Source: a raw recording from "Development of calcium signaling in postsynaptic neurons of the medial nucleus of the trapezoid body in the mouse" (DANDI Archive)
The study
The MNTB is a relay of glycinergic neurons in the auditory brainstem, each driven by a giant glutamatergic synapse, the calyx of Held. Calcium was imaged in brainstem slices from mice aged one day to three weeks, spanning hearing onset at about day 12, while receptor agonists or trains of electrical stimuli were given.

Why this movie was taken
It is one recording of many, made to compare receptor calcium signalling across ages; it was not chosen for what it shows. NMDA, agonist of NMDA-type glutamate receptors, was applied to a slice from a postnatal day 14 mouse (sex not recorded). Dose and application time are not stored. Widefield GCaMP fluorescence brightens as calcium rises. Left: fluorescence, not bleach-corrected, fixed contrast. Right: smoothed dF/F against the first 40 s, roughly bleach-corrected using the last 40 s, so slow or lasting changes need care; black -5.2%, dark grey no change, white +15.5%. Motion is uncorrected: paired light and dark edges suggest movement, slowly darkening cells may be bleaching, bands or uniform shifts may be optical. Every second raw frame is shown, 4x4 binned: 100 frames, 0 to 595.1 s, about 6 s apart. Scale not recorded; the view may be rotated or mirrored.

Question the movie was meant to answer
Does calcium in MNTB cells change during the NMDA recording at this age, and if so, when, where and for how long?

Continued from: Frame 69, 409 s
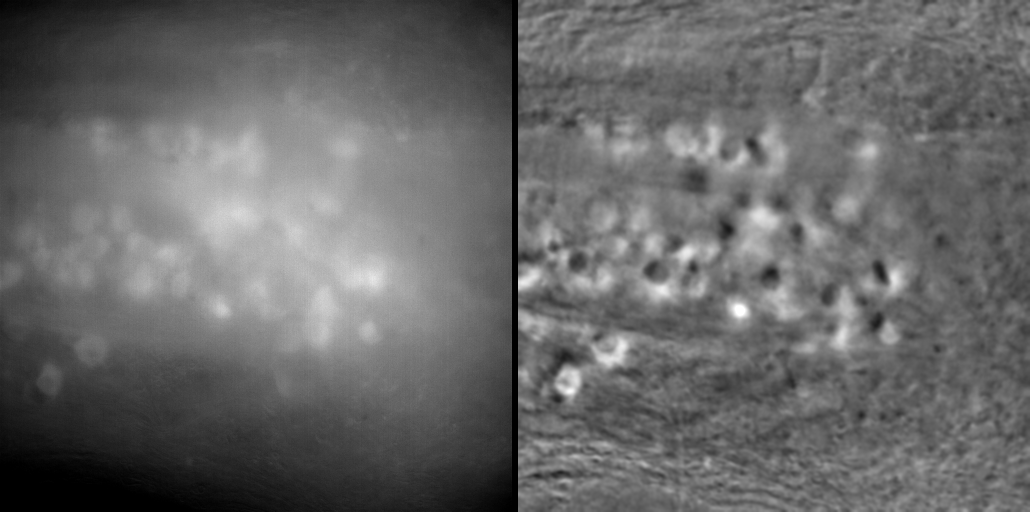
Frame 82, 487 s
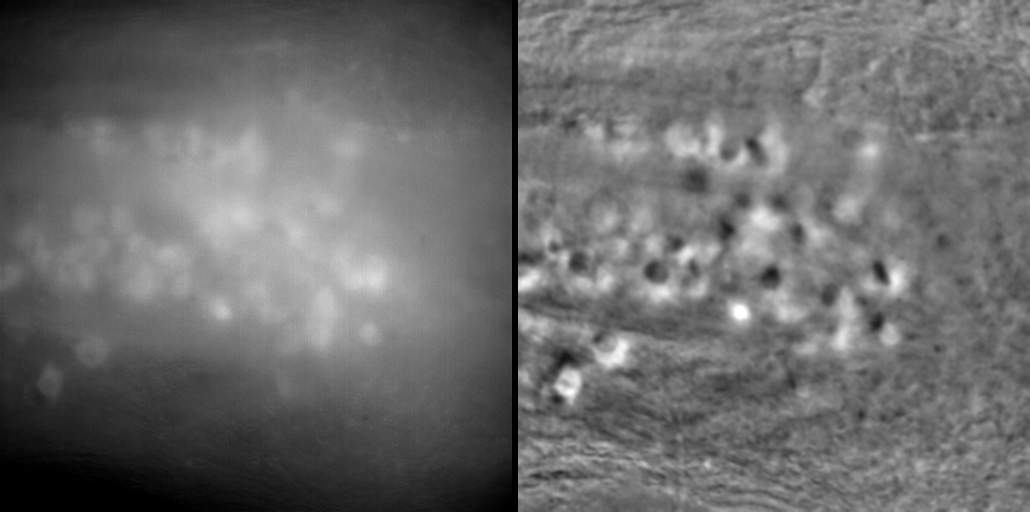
The MNTB neurons stay in the same nearly fixed state for another 78 s, with no new soma clearly recruited and no rapid burst or general return to baseline. The compact soma at the band's edge remains evenly filled in dF/F and distinct in raw fluorescence. It first rose at about 138 s and has not dropped back, so its calcium has probably been raised for more than five minutes, although its level is uncertain because its focus changed. Slow extrusion or lasting receptor drive would both explain this, and the plateau cannot tell them apart.

The two cells outside the band seem to change, but mainly by moving. Both shift slightly in raw fluorescence, and the dark area on one side deepens as the opposite side stays bright; one ring also looks more filled, which a focus change could produce. Neither is good evidence of new calcium entry. A faint streak between two somata at the quieter end becomes a little clearer, perhaps a process or out-of-focus neuropil, but a dark mark deepening beside it suggests drift there too. Washout or recovery is still not evident.

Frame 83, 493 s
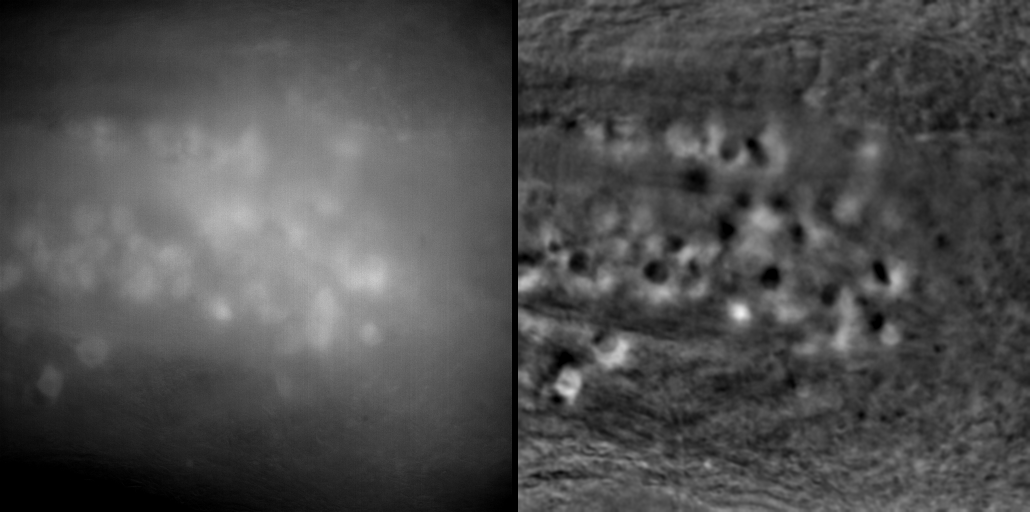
The MNTB neurons show no separate calcium change over these 6 s. The whole field loses about 4% of its fluorescence at once, and responding somata, dark-centred cells, the neuropil between them and the tissue beyond the labelled band all fall together. Calcium clearance after washout should be strongest in cells that had raised their calcium and develop at cell-specific rates, as the earlier relaxations did. A simultaneous drop of similar size in labelled and unlabelled tissue instead points to a step down in illumination or detection.

The compact soma at the band's edge also looks dimmer, yet it stays evenly filled and clearly above its surroundings, so its calcium is probably still raised. The dark centres look deeper only because the same shift is added to them; their shapes and contrast with their rims barely change. Neither recovery nor new NMDA-receptor drive can be inferred here.

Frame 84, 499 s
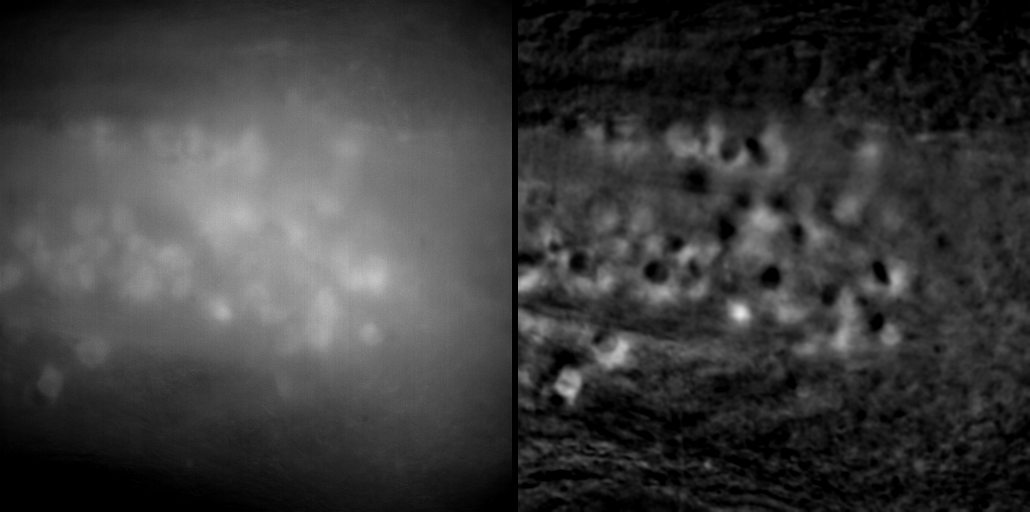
The MNTB neurons again hold their calcium steady, with no soma recruited and none recovering over these 6 s. The compact soma at the band's edge stays evenly filled and well above its neighbours, and the other pale somata and dark-centred cells keep their shapes and local contrast. Whatever sustains its calcium, whether continuing NMDA-receptor current or slow extrusion, has not visibly changed.

The dF/F map darkens further, by about 6% in the rows at the two margins but by less than 1% across the middle. Clearance after washout would be expected to show the reverse, with the largest falls in neurons that had responded. Within any one row, labelled and unlabelled tissue lose the same fraction, so this is the straight-banded optical fluctuation of the margins again. The field as a whole stays at the lower level it reached at 493 s. The two cells outside the band remain bright against that darker tissue, but their extra contrast is not new calcium entry.

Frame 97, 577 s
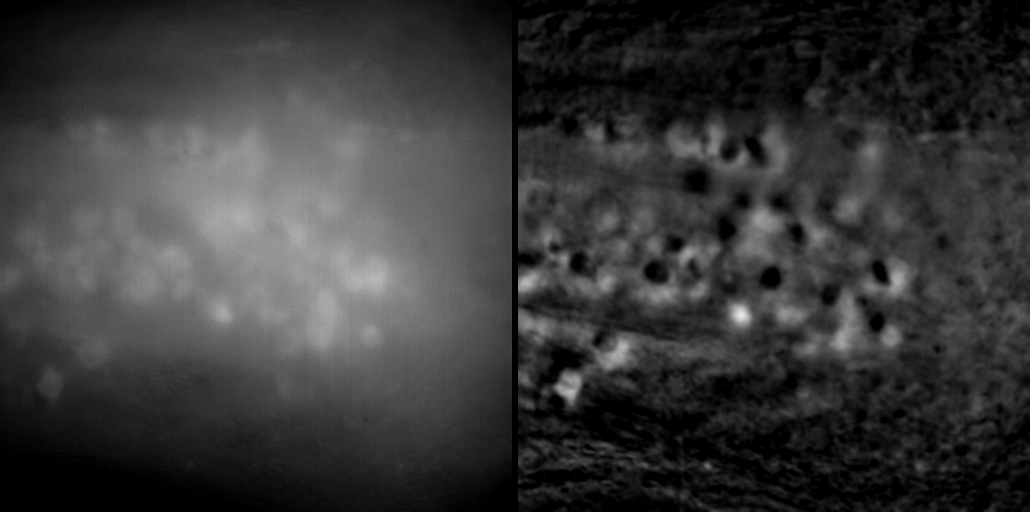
The MNTB neurons stay in the same state almost to the end of the recording, with no new soma recruited, no burst and no general recovery. The compact soma at the band's edge remains evenly filled in dF/F and distinct in raw fluorescence. It has stood above its surroundings since about 138 s, so its calcium has probably been raised for about seven minutes. That could mean continuing NMDA-receptor current, or calcium that the cell can no longer extrude. The other pale rims and dark centres keep their shapes and remain ambiguous.

The tissue at the margins brightens by 511 s and darkens again by 565 s while the somata hold their local contrast, supporting the optical reading at 499 s. Outside the band, the dark area beside one cell enlarges as the cell shifts slightly, which is drift rather than falling calcium.

The light lost at 493 s has not come back. A bleach correction anchored to the last 40 s counts that loss as fading, so it lifts the whole dF/F map in the minutes before the step, and a slow field-wide recovery could be hidden. The firmest evidence for calcium entry is therefore rises that exceed their surroundings: the somatic rises between about 48 s and 250 s, and the regional rise within the labelled band.

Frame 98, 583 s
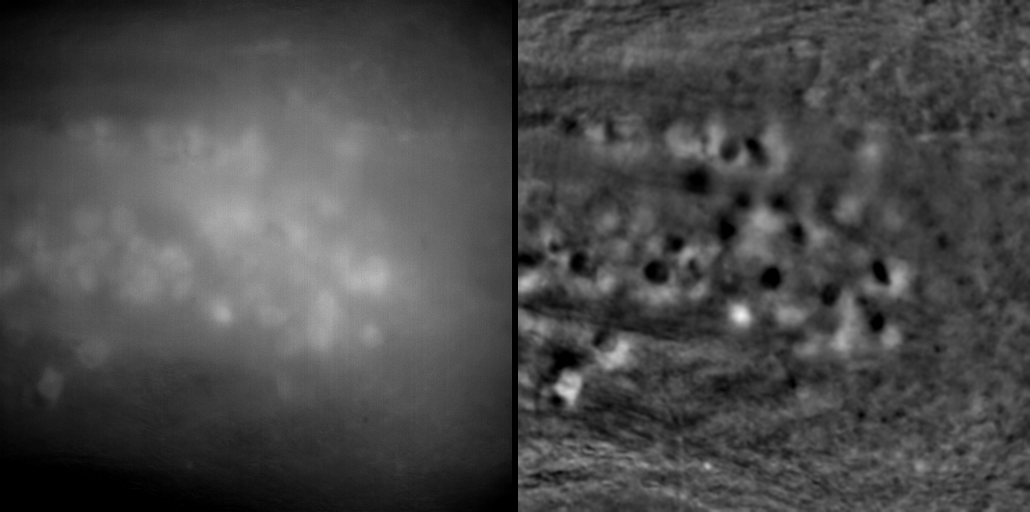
The MNTB neurons show no calcium change of their own over these 6 s: no soma joins, none recovers, and the compact soma at the band's edge stays evenly filled and distinct in raw fluorescence. Its calcium is probably still raised, with no sign yet of washout or faster extrusion.

The tissue at the margins rises by about 5%, from well below baseline to near it, while the labelled somata and the neuropil between them barely move. Calcium entering through NMDA receptors should register mainly where GCaMP-filled cells and their dendrites lie, so a lift concentrated outside them, in straight bands that ignore tissue type, is again optical. The pale rims and dark centres keep their shapes, including around the two cells outside the band, so displacement still limits what they say about calcium. The darkest centres sit at the display floor, where small changes would be hidden.

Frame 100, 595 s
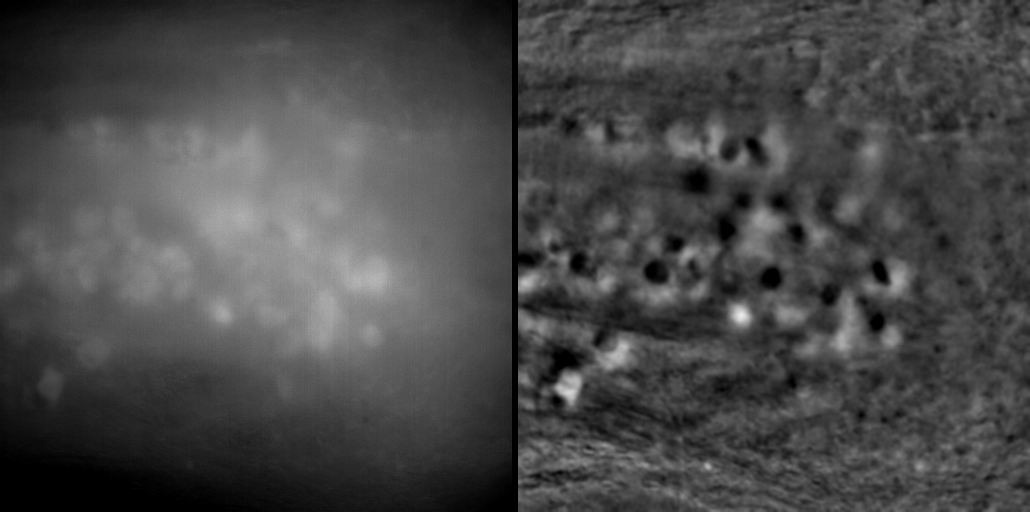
The MNTB neurons end the recording in the nearly fixed state they have held for minutes: no soma joins or recovers over these last 12 s. The compact soma at the band's edge is still evenly filled and distinct in raw fluorescence. It has stood out since about 138 s, so its calcium has probably stayed raised for more than seven minutes, with its return never captured. The whole field dims by less than half a percent, too little and too uniform to mean clearance.

For the question asked, calcium does rise during this recording at this age, in single somata from about 48 s, in several cells and their neuropil together at 102 s, and across the labelled band mainly from about 170 to 240 s. Some rises fade within tens of seconds and others last minutes. In other recordings of this study that show a widespread agonist response, it begins at about 150 to 170 s. If the schedule is shared, the early events here are spontaneous and the later, broad rise is the likelier NMDA response. That would suggest functional NMDA receptors after hearing onset, probably with help from voltage-gated channels. Without an application time or antagonist, NMDA cannot be proved the cause, and drift leaves the late rims and dark centres unresolved.

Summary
MNTB principal neurons receive glutamate from one calyx of Held each. NMDA receptors can admit calcium directly, and depolarisation both relieves their magnesium block and opens voltage-gated calcium channels. Clearance opposes that entry. Until about 48 s no soma showed a convincing rise. One neuron then brightened at 48 to 54 s, and at 102 s at least four cells and the neuropil around them rose within one 6 s sample. More somata climbed from about 126 to 162 s. From about 170 s recruitment quickened and the neuropil brightened across the labelled band, cresting at one end by about 204 s and at the other by about 240 s. Some rises faded within tens of seconds, at least two cells rose twice, and others stayed raised for minutes. Early leaders relaxed as new cells joined. Recruitment had nearly stopped by 331 s, and one compact soma, raised since about 138 s, stayed bright to 595 s. Over the same period the cells shifted and blurred, so most late dark centres and pale rims cannot be read as calcium. Brightness changes at the margins were mostly optical, and a step loss of light at 493 s never reversed.

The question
Partly answered. Calcium very probably rose in scattered labelled somata, mainly within the MNTB band, with onsets from about 48 s to 250 s, and more diffusely across the band up to about 240 s. Typical somatic rises were 2 to 5% above the surrounding tissue. Individual rises lasted from about 10 s to several minutes; the compact soma was raised for more than seven minutes, though part of its later gain is sharper focus. Later durations in most cells are uncertain because of displacement and defocus. The bleach correction uses frames after the light loss at 493 s, so it overstates dF/F in the middle of the recording and could hide slow recovery. NMDA is a plausible but unproven cause. In two other P14 NMDA recordings, a P14 AMPA recording from the same mouse and a P7 NMDA recording, the widespread response began at about 150 to 170 s. If the schedule was the same, the events here before about 150 s were probably spontaneous, and the broad later rise is the likelier NMDA response. Latency still cannot be measured without the application time.

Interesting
1. Neighbouring neurons differed in onset and persistence, as when one levelled off and lost its lead while its neighbour climbed at 186 to 204 s. Receptor number, membrane potential or clearance may vary between cells. I am fairly confident of the difference, not its cause. Brief NMDA puffs onto single cells during patch recording, with and without calcium-channel blockers, would separate these.

2. Several cells and their neuropil rose together at 102 s, probably before any agonist. Shared synaptic input, or glutamate release onto a cluster, could cause this. Confidence in the synchrony is high, in its origin low. A longer drug-free baseline, then tetrodotoxin and glutamate-receptor blockers, would test it. Some of these cells were barely visible at rest, while the brightest soma showed no clear rise.

3. Somata shifted unevenly. The drift was slow from the start and sped up several-fold at one end of the band from about 200 to 270 s, just after calcium signal there had crested; sharpness fell later. This could be swelling from sodium, chloride and water entry under NMDA, or mechanical drift. Confidence in displacement is high, in swelling low. Volumetric imaging with a calcium-insensitive marker, comparing vehicle, NMDA and NMDA plus antagonist, would test it.

